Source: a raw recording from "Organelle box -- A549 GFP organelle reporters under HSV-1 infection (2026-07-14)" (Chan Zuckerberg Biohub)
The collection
Live A549 human lung adenocarcinoma cells, each well carrying one GFP-tagged organelle marker, are filmed uninfected or with mCherry-tagged herpes simplex virus 1 (HSV-1) at MOI 3. This marker has 18 uninfected fields and 32 infected ones.

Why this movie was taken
It is one uninfected control field, not chosen for what it shows. Top left: GFP-tagged PNPLA2, a marker for lipid droplets, as a maximum projection that may not span the whole cell depth. Top right: label-free phase, one plane. Bottom left: the virus's mCherry channel, which would report infected cells, one plane. Bottom right: Hoechst (DNA), one plane. Spinning-disk confocal, 0.351 µm per pixel. There are only 7 frames, at 0, 3, 6, 9, 12, 15 and 18 h after virus was added to the infected wells, so cells can move, divide or detach unseen between frames. Fluorescence is reduced in size, with gamma 0.7 and fixed contrast; the brightest parts can saturate. Bleaching, drift and focus are not corrected. Fields of one well may overlap and are not independent replicates.

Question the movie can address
Without virus, do the GFP-PNPLA2 pattern, the cells and their nuclei change over 18 h, and if so how?

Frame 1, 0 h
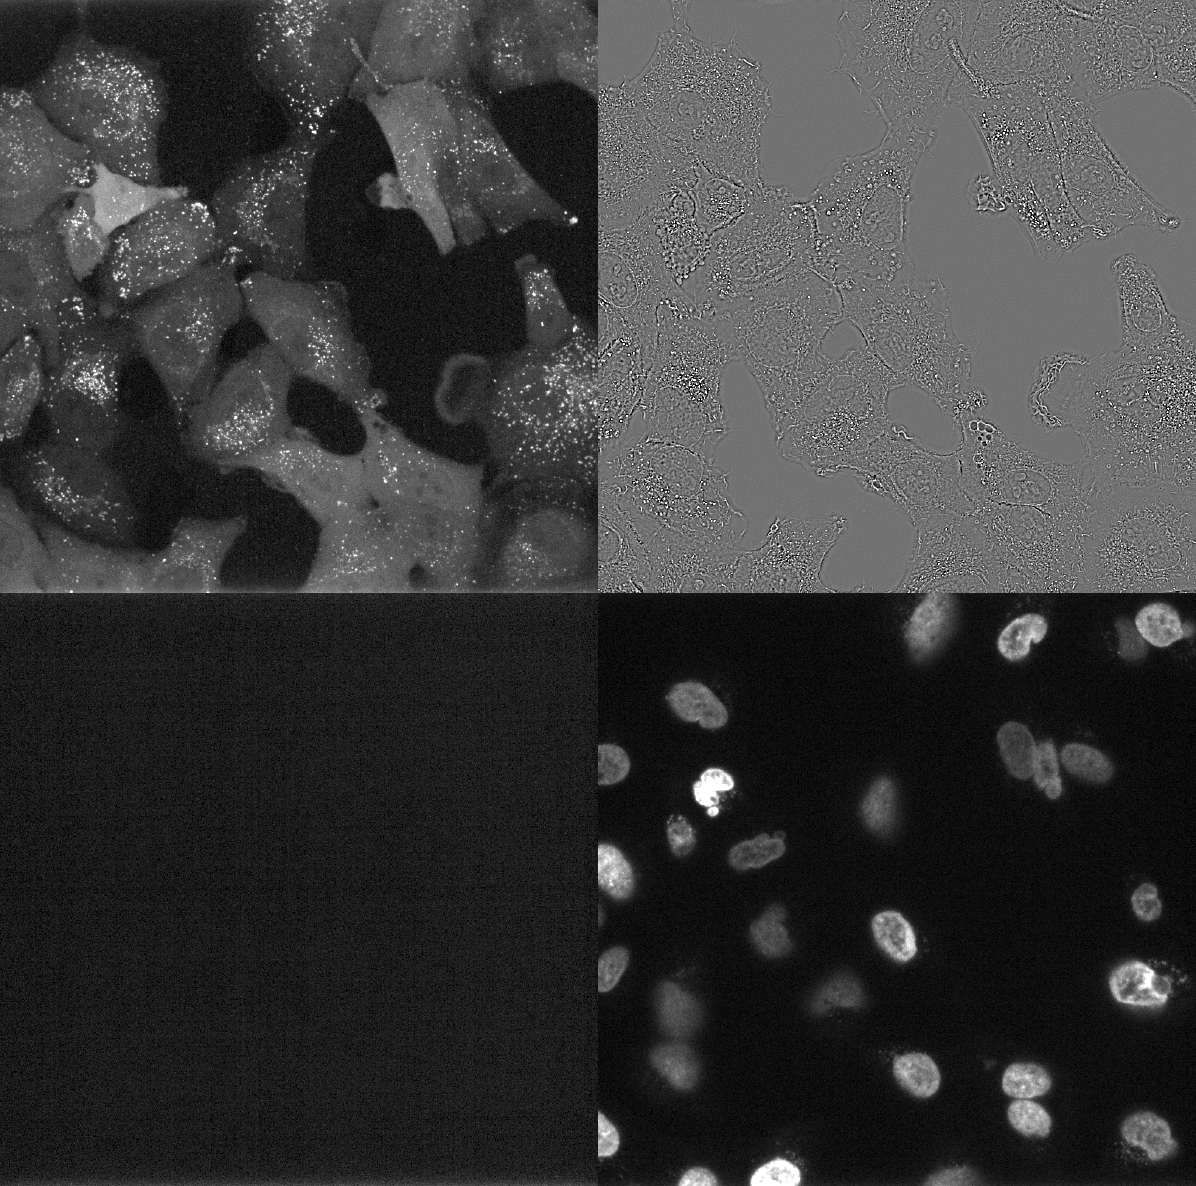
These A549 lung carcinoma cells carry GFP-tagged PNPLA2 (ATGL), the lipase that takes the first fatty acid off stored triglyceride. In other cells, the enzyme is divided between droplet surfaces and a dispersed pool, and its activity depends on partners such as CGI-58 and G0S2, so GFP reports where the lipase is, not how fast it works. This uninfected well tests how much droplets, cells and nuclei change over 18 h without HSV-1.

The cells are spread in connected islands with open substrate between them, and the empty mCherry channel fits the absence of virus. PNPLA2 already differs strongly between neighbours: many cells hold dozens of puncta, often clustered beside the nucleus, probably lipid droplets, while others carry mostly diffuse GFP. High lipase expression could have depleted droplets in the latter, or they may simply store less lipid.

Most nuclei are oval interphase nuclei, several are indented or blebbed, and no clear mitotic figure is visible. One shrunken cell, with intense, nearly uniform GFP, contains a very bright, lobed and fragmented nucleus, so it is probably dying, showing that some damage occurs without virus. Hoechst specks outside several nuclei could be micronuclei, cytoplasmic DNA or dye trapped in vesicles. Faint, blurred nuclei probably lie outside the single focal plane.

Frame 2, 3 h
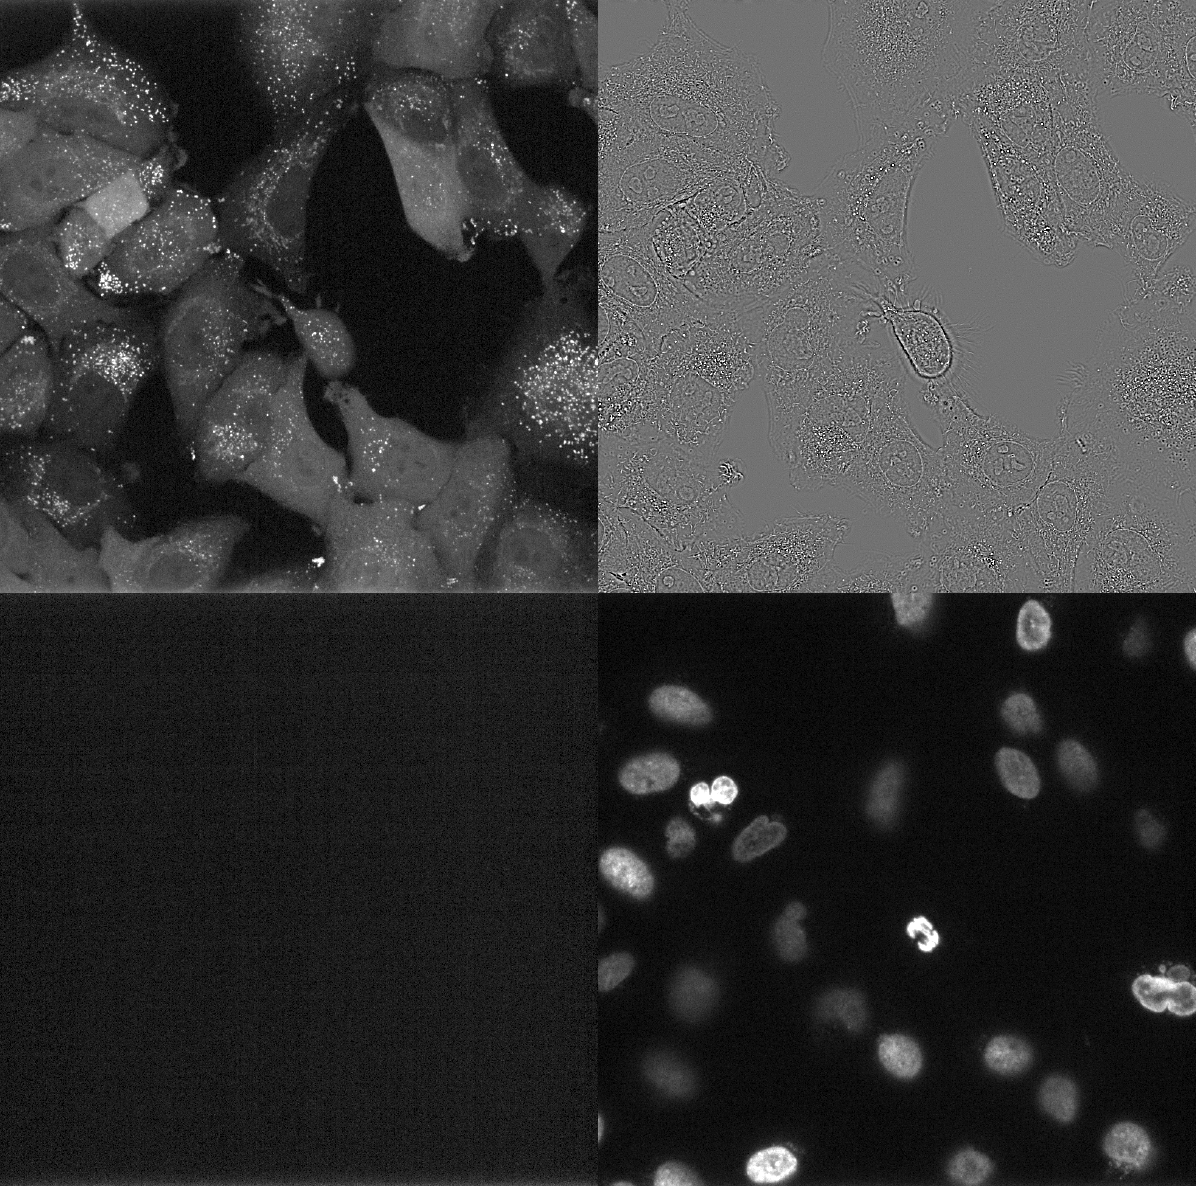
One cell at the edge of the open space has probably entered mitosis. At 0 h it was spread, with an oval interphase nucleus; now its body is rounded and tethered by fine retraction fibres, and its chromatin is a compact, very bright ring, as in prometaphase. Apoptotic condensation is possible, but the smooth, unblebbed outline favours division. Its PNPLA2 puncta, clustered beside the nucleus at 0 h, are now scattered through the rounded body: about 20 can be counted, against about 35 before, so droplets persist into mitosis, although the projection may miss some in a taller cell.

Elsewhere, cells migrate and reshape, and two touching nuclei have moved apart, perhaps newly divided sisters. The droplet-rich cell with the lobed nucleus now gathers its puncta into a denser mass, suggesting that droplets were repositioned; three-hour sampling cannot exclude turnover.

The cell I called probably dying remains attached and retains strong GFP, now with two bright rounded nuclear lobes. That makes rapid lysis unlikely, leaving slow death or an abnormal multilobed nucleus. mCherry stays empty.

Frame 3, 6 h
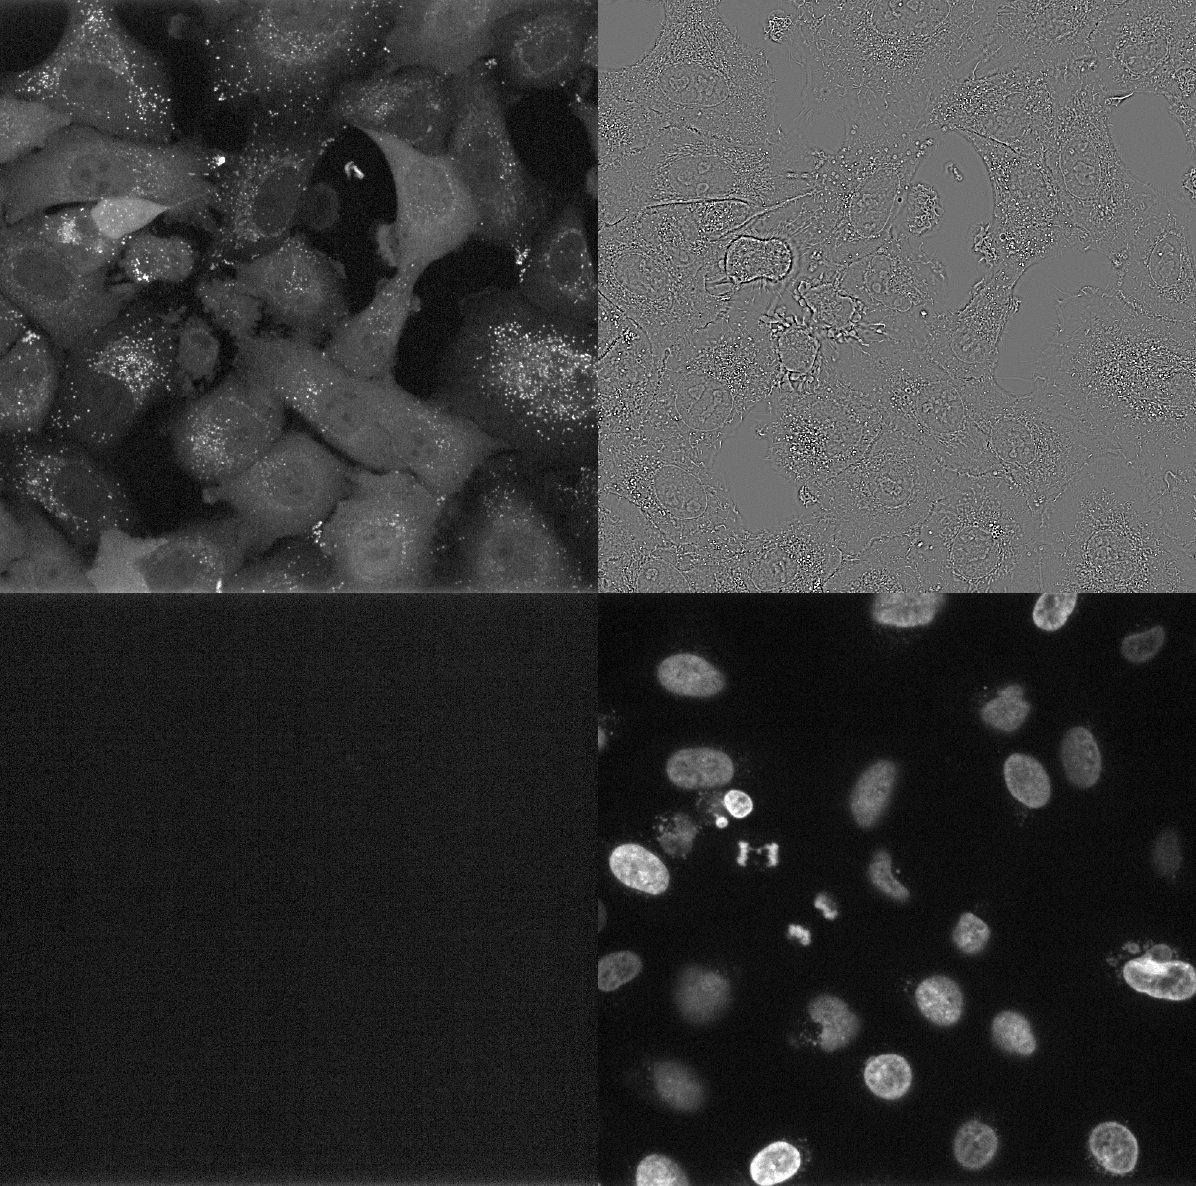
These uninfected cells are actively dividing, with two neighbours caught separating their chromosomes. Both probably came from cells that had indented, uncondensed nuclei at 3 h, so an irregular nucleus did not prevent mitotic entry. In the rounded anaphase cell, spindle forces have pulled apart two parallel chromatid sets about 10 µm, but Hoechst-positive material remains between them, probably lagging chromosomes or broken bridges. In other cells such errors can form micronuclei. The second pair is later, with separate, compact chromatin masses in two blebbing daughters.

The 3 h prometaphase cell probably divided too: its condensed chromatin is gone, and two small interphase nuclei now lie nearby, which weakens apoptosis as an explanation.

The anaphase cell keeps its PNPLA2 puncta, but the brightest are packed at one end, where its mother had clustered them, so the daughters could inherit unequal shares. The later daughters show mostly diffuse GFP with few puncta, although their mother held dozens at 3 h; droplets may have shrunk, lost lipase or left the imaged depth. Bright puncta are also fewer across the field. The suspected dying cell is now elongated and still strongly GFP-positive, with one large and one small round nuclear body, favouring a living, abnormal nucleus. mCherry remains empty.

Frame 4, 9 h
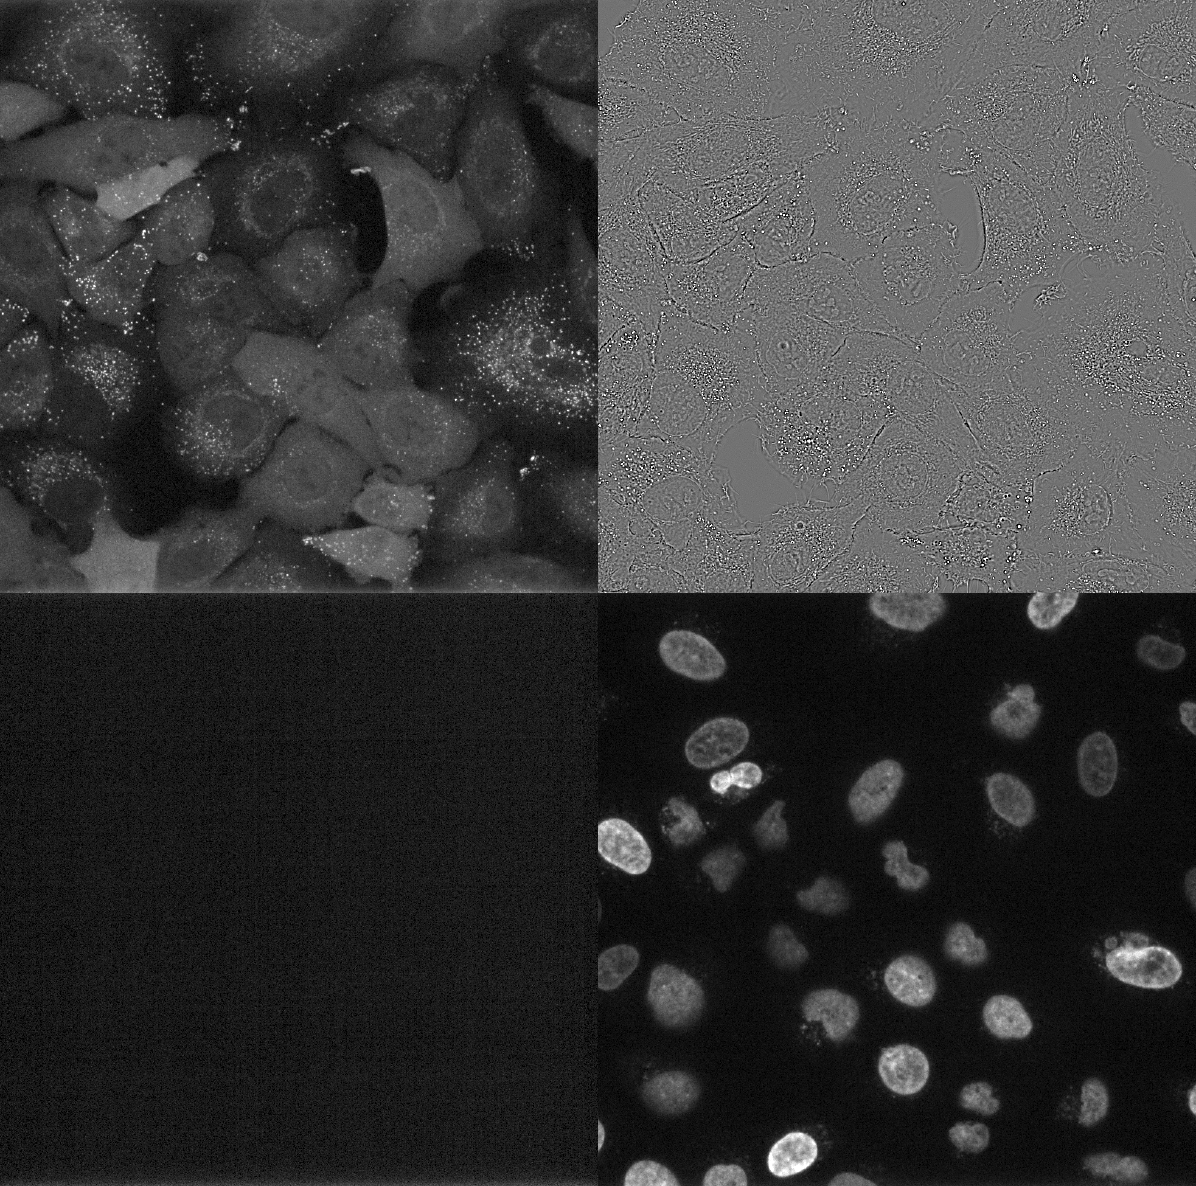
Both dividing cells have completed mitosis, and their daughters have decondensed their chromatin and spread back into the sheet. Each pair now has two dim, small interphase nuclei, pointed or indented, as expected while nuclei re-expand. No distinct micronucleus is visible where the chromatin lagged, so it may have rejoined a daughter nucleus, although one focal plane could miss it.

Two more cells near the field edge probably divided unseen: each single nucleus has been replaced by two smaller ones. One of these pairs has brighter, mostly diffuse PNPLA2 with scattered puncta; their probable mother was already well above the field's typical GFP at 6 h, so they probably inherited a high lipase level, with compact shape adding little. The anaphase cell's daughters both retain puncta, with more than twice as many in one, the side where bright puncta were packed at 6 h, so droplets were probably inherited unequally.

The large droplet-rich cell has dispersed its dense cluster around the nucleus, so that gathering was reversible. The abnormal nucleus is again two-lobed, within a spread, strongly GFP-positive cell, further weakening my early suggestion of death. Open spaces narrow as cells spread; mCherry remains empty.

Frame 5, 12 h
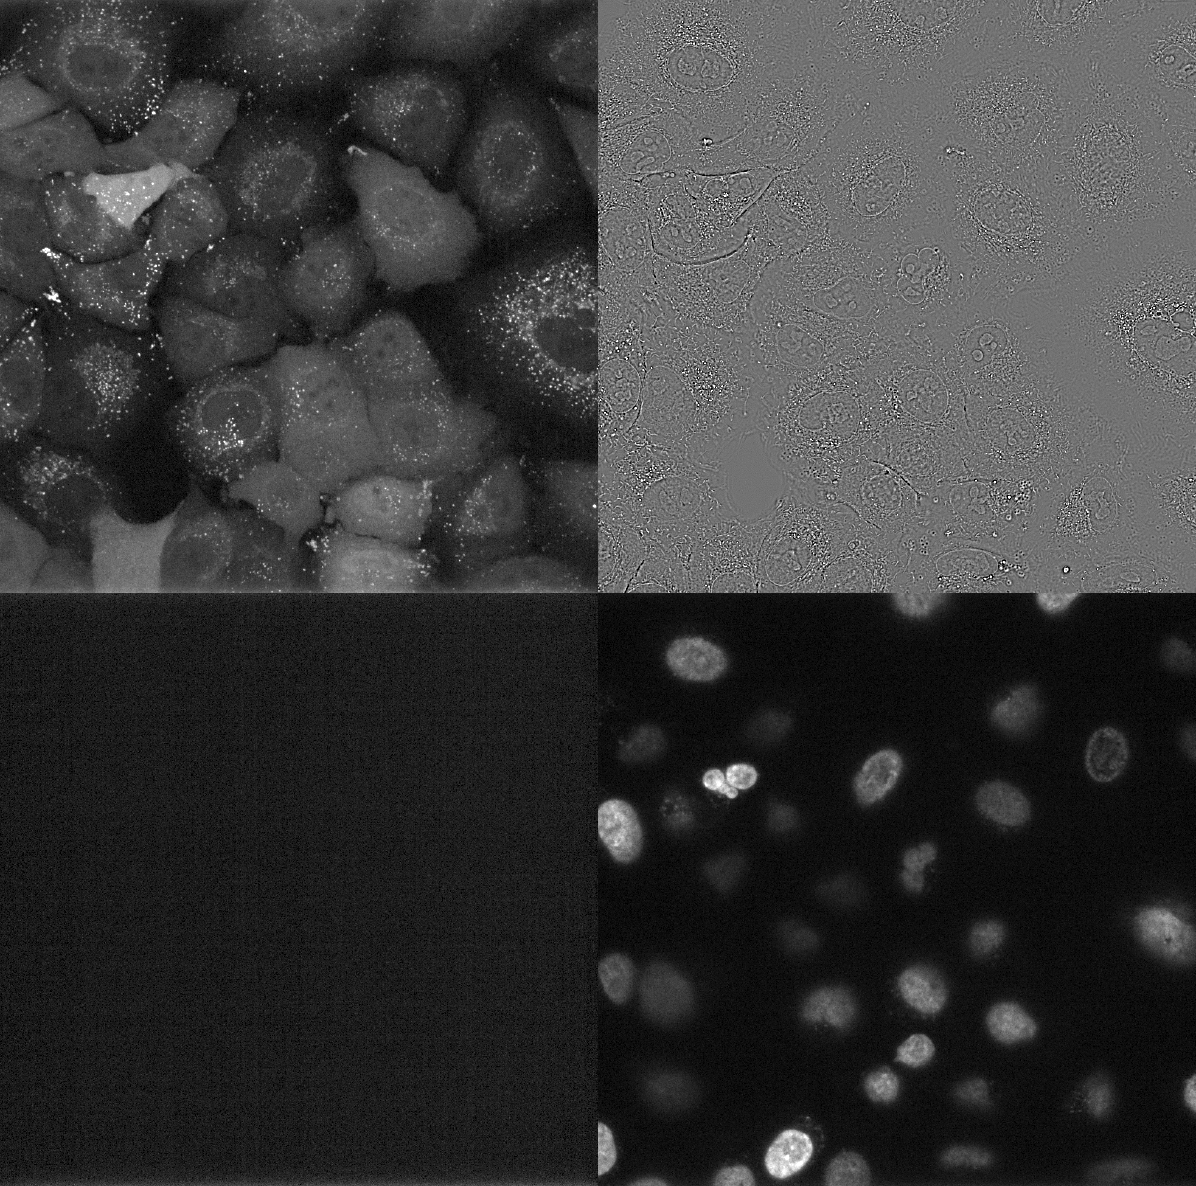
At least two more uninfected cells have divided unseen and returned to interphase. A round nucleus near the remaining gap has become two small, bright nuclei. A long, mostly diffuse-GFP cell has been replaced by two shorter cells with faint nuclei. One of these has more PNPLA2 puncta than its sister, perhaps because the mother's puncta lay mainly near one end, so droplets may have been shared unequally.

The bright daughters near the bottom edge have spread without dimming: their diffuse PNPLA2 is about a fifth brighter than at 9 h, only partly matched by a slight field-wide brightening. Compact shape alone therefore does not explain their signal, and a high inherited or rising lipase level fits better. Spreading has also closed the crescent-shaped gap between neighbours. One cell has gathered its puncta into a brighter cluster beside its nucleus, while the large droplet-rich cell keeps its puncta dispersed.

One nucleus now has a Hoechst-rich rim and a dim interior. With mCherry still empty, this chromatin margination cannot be credited to HSV-1; early condensation or a different focal level is possible. The abnormal nucleus now shows a third small lobe, but its cell remains attached and strongly GFP-positive.

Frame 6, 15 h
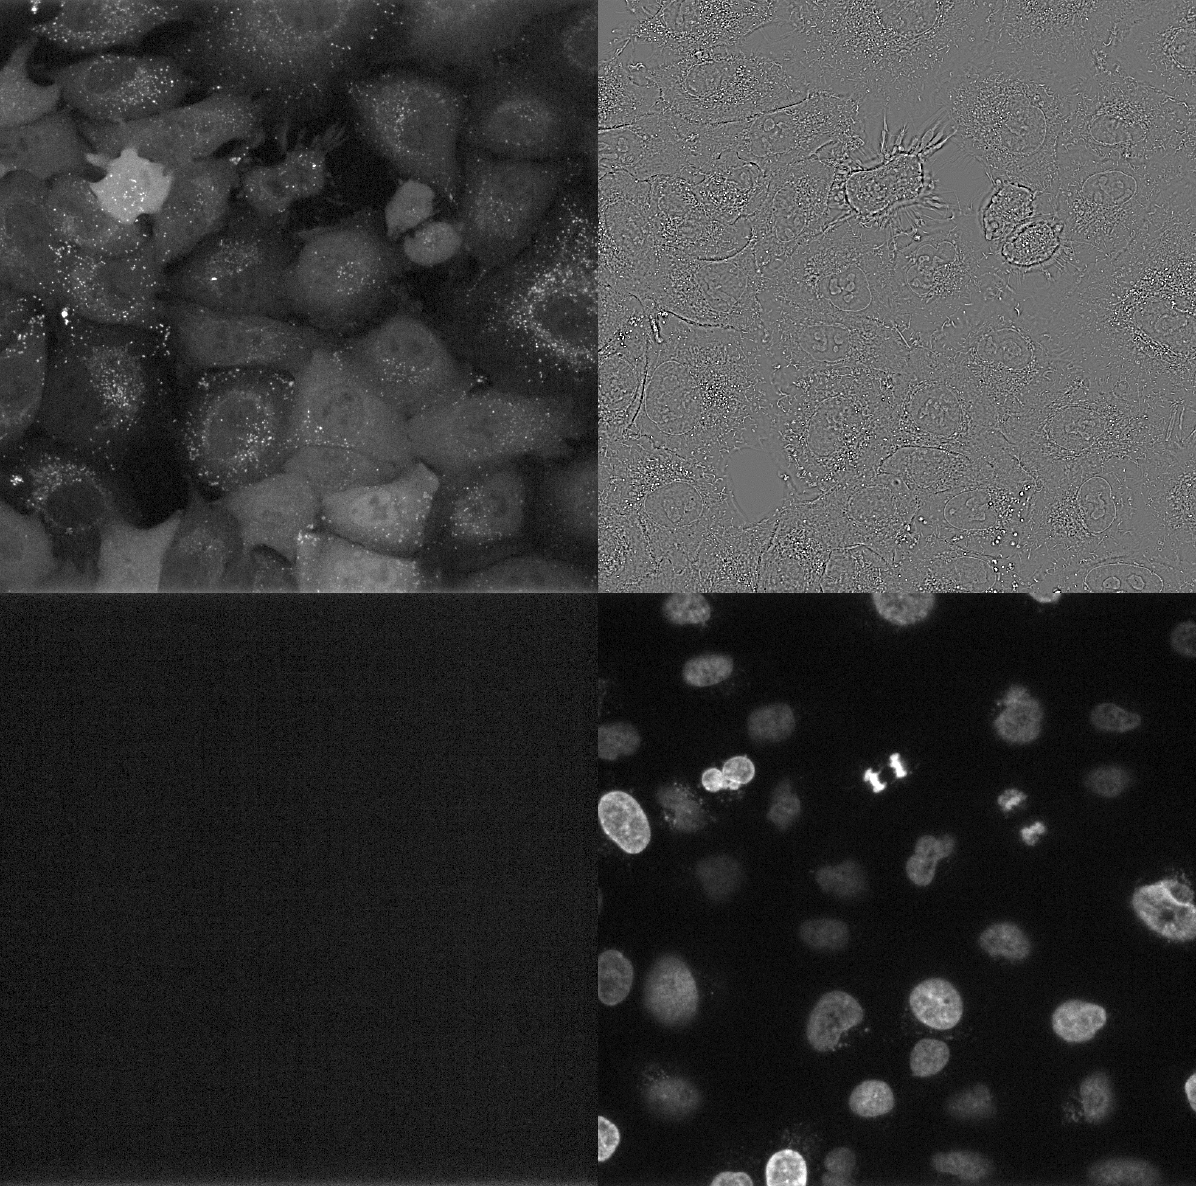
Division continues in the uninfected cells, and PNPLA2 broadly follows each cell's earlier pattern through it. A puncta-bearing cell with an uncondensed oval nucleus at 12 h has rounded up on retraction fibres and separated two compact chromosome sets. This anaphase looks cleaner than the 6 h one, with no obvious chromatin between the sets. Its neighbour, largely diffuse for GFP, is later: two compact, touching daughters hold small, still condensed chromatin masses. They are again mostly diffuse.

The rim-stained nucleus has been replaced by two smaller, dim nuclei in neighbouring cells, so the margination I noted at 12 h was probably prophase, a useful caution when reading rim-like chromatin in infected wells. A droplet-rich cell at the field margin also probably divided unseen, with puncta in both apparent daughters.

Bright puncta fall by about a third across the field while total GFP changes little, so the lipase appears less concentrated on droplets. The large droplet-rich cell shares this decline but keeps many puncta; its nucleus again shows the deep cleft already visible in the first hours and lost in the blurred 12 h view. The cell with the abnormal lobed nucleus has retracted into a spiky shape yet remains strongly GFP-positive, so stress is possible but death unproven. mCherry remains empty.

